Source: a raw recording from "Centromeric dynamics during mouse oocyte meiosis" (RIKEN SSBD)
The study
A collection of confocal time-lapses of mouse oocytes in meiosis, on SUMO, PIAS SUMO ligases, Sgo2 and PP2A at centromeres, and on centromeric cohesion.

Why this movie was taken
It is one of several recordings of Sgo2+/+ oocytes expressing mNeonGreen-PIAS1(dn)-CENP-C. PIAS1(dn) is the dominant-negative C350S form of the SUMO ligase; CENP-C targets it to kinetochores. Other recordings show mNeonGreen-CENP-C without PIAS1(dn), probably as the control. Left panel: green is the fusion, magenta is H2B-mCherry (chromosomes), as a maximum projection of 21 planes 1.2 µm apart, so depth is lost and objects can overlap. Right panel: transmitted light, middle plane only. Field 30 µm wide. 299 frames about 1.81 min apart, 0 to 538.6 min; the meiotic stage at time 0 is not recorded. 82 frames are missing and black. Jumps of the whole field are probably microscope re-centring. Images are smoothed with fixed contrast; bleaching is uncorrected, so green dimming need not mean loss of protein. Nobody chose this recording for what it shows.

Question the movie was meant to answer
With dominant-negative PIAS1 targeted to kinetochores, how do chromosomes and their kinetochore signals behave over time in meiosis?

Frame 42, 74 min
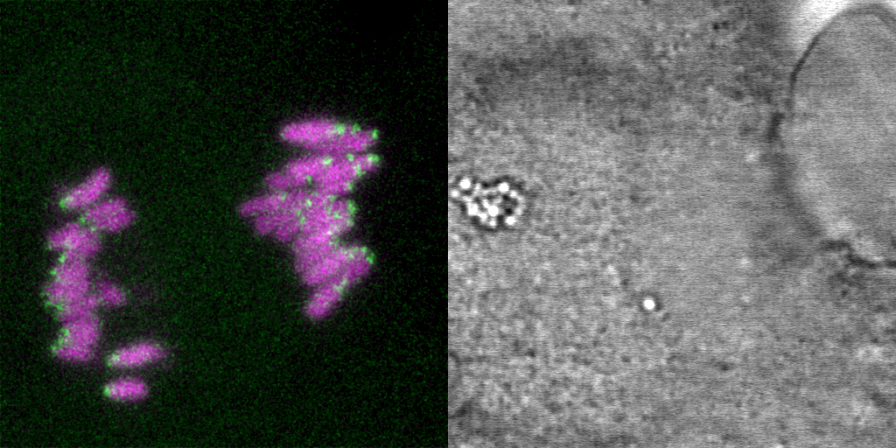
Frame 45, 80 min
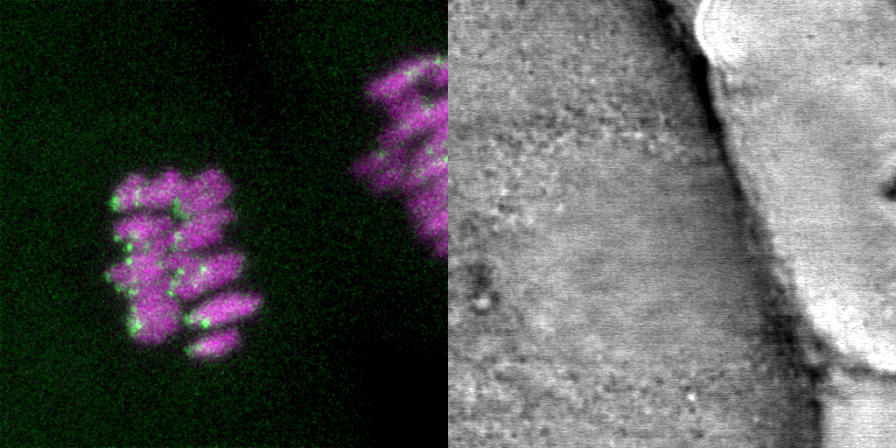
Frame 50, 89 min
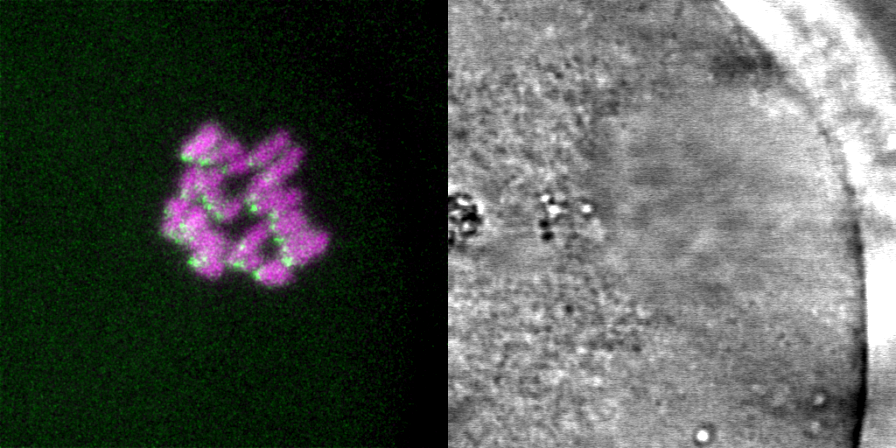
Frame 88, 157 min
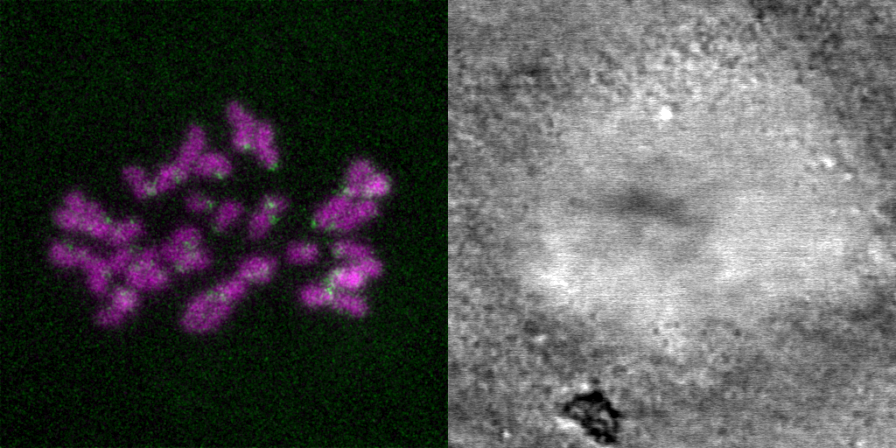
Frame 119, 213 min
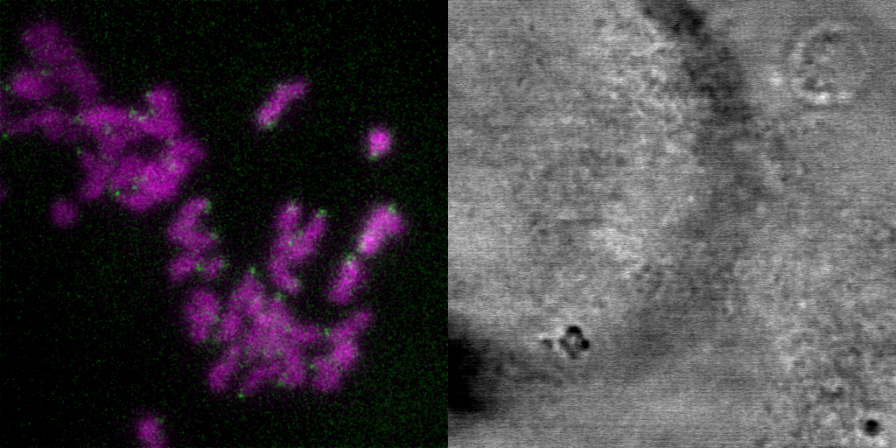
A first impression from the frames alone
Sisters seem to part within a narrow window, as the compact set opens in early meiosis II and before any bipolar alignment. Seen: the set is a closed ring at 89 min and a compact mass at 107–123 min, loosens from about 134 min, shows bodies with two arms and signal near the junction at 154–157 min, and includes isolated rods with one-ended signal by 161–168 min. Known: Sgo2–PP2A protects centromeric Rec8 through anaphase I, and oocytes lacking Sgo2 separate homologues and then lose sister cohesion. Inference: weakened centromeric cohesion may survive anaphase I and yield when spindle forces return, or sisters already released may stay crowded until then. These two models place the defect at different times.

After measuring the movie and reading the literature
Loose sister chromosomes appear as second meiosis begins
In all three mouse eggs with a disabled SUMO enzyme at their kinetochores that finished the first division, loose pieces that look like single chromosome halves appeared as the clump left by that division opened, about 70 to 100 minutes later, but the flattened images do not show when the bond between halves was lost, and no normal egg was filmed this far for comparison.

A mouse oocyte ends its first division with twenty chromosomes, each of two sisters that should stay joined until fertilisation. These oocytes carry a dominant-negative SUMO ligase at their kinetochores, and the reader proposed that sisters part as the set left by the first division opens.

Three tests that this needs cannot be run: cohesin staining, 3D tracking, and a control that reaches meiosis II (0 of 2 opened controls did). Cause and bond loss are therefore untested.

The sequence is there in 3 of 3 oocytes that finish meiosis I. In L5, anaphase falls at 70-74 min, the set is tightest near 100 min, and it opens at 150-157 min, while diffuse green leaves the chromatin. One-ended bodies follow, but in L5 they are only 13 of 33 body-frames, with 12 showing no spot and 8 two or more; in L8 14 of 22; in L3 6 of 6 at 179 min.

When do sisters part? A pair test that works on a control oocyte (0.63-0.79 close pairs against 0.22-0.24 by chance) gives mixed answers. In L5 close pairs fall from 0.64 at 139 min to 0.11 at 157, as the reader's window would predict, but chance pairing falls too, from 0.45 to 0.26. In compact L8 close pairs often exceed chance. L3 speaks against a late window: at 52-54 min, 35 spots with fewer close pairs than chance, although later L3 frames return to chance or above. Control metaphase kinetochores read as one spot per sister pair, so 35 spots in a set of twenty chromosomes means that most sister kinetochores are already resolved. In one L3 body, two arms with separate spots at 89 min become a free rod at 105 min, before the rest opens.

Projection could have produced part of this. It hides second kinetochores, makes unrelated spots look paired, and can only shorten distances, so it may create false close pairs and false one-ended rods; it would not create the wide spacing in L3. Smoothing merges spots under about 0.4 µm.

Resolved kinetochores are not lost cohesion: they split normally by late telophase I (PMC8629431). So early loss is favoured modestly, about 60%, not shown.

The biology is known. PMC12436617, the nearest paper opened, cites Ding et al. 2018 for SUMO and PIAS being required after anaphase I. That paper, the probable source, could not be opened; from memory it places loss at telophase I. New here is only timing in three oocytes without a control.

Verdict: opening and loose bodies confirmed, the moment of parting not shown, the main point in the source paper.

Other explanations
1. Weakened but intact cohesion broken by microtubule force at opening (the reader's window). FOR: close-pair fraction falls at opening in L5 (0.64 at 139 min to 0.11 at 157) and excess close pairs are seen in compact L8; V-shaped bodies at opening in L5 and L8. AGAINST: chance pairing falls too (0.45 to 0.26); in L3 few close pairs at 52-54 min and one body opening at 89-105 min. About 30%.
2. Sisters part at anaphase I onset, as without Sgo2. FOR: 38 spots in the upper L3 set at 40 min, minutes after onset (the crop may include spots of the other set); PIAS1(dn) metaphase I plates already give 40-59 spots in most frames against 37-41 in controls, so some sister kinetochores may be resolved before anaphase. AGAINST: anaphase sets travel as compact rods with no obvious loose chromatids. About 10%.
3. One-ended rods are dyads with a hidden second kinetochore. FOR: projection, dim green, 12 of 33 L5 body-frames without any spot. AGAINST: the L3 rod keeps one spot in 5 of 5 frames while turning. About 10-15%.
4. The opening itself is a defect. AGAINST: the telophase set normally disperses on entering meiosis II (established knowledge; not tested here).
5. Drift, bleaching or missing frames. AGAINST: area and component counts use H2B within single frames; repeats in 3 of 3 oocytes. Under 3%.

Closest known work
Nearest paper opened: PMC12436617. It cites Ding 2018 for SUMO and PIAS being required for pericentromeric cohesin after anaphase I, and finds single chromatids when separase stays active across the meiosis I-II transition. Same vulnerable interval, different perturbation. What remains new here is only a minute-scale description in three oocytes, without a control. PMC8629431 (opened): sister kinetochores split normally by late telophase I while pericentromeric cohesin holds dyads; this is why resolved spots do not date cohesion loss. PMC5612927 (opened): Mps1 inhibition gives single sisters after meiosis I and sometimes in anaphase I; Sgo2 loss acts in anaphase I. PMC8013787 (opened): deprotection in meiosis II by APC/C, not tension; different stage. PMC7617652 (opened): SGO2 bridge loss in human oocytes; other cause. Ding et al. 2018: not opened, no PMC id found; same perturbation and, by title, same conclusion.

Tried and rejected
My first draft said spot spacing had no working positive control; the control of checks shows that it detects pairs, so its results now count, including those against a late window. Median spacing as a clock of parting: rejected, since it follows density. A low threshold gave 60-300 noise spots: discarded. A run of the spot test crashed and was repeated. Counting chromatids from components: rejected, bodies merge in projection. The L5 body at 161-168 min as a tracked split: rejected, its parts have separate spots throughout. Controls L1 and L7 stay in meiosis I.

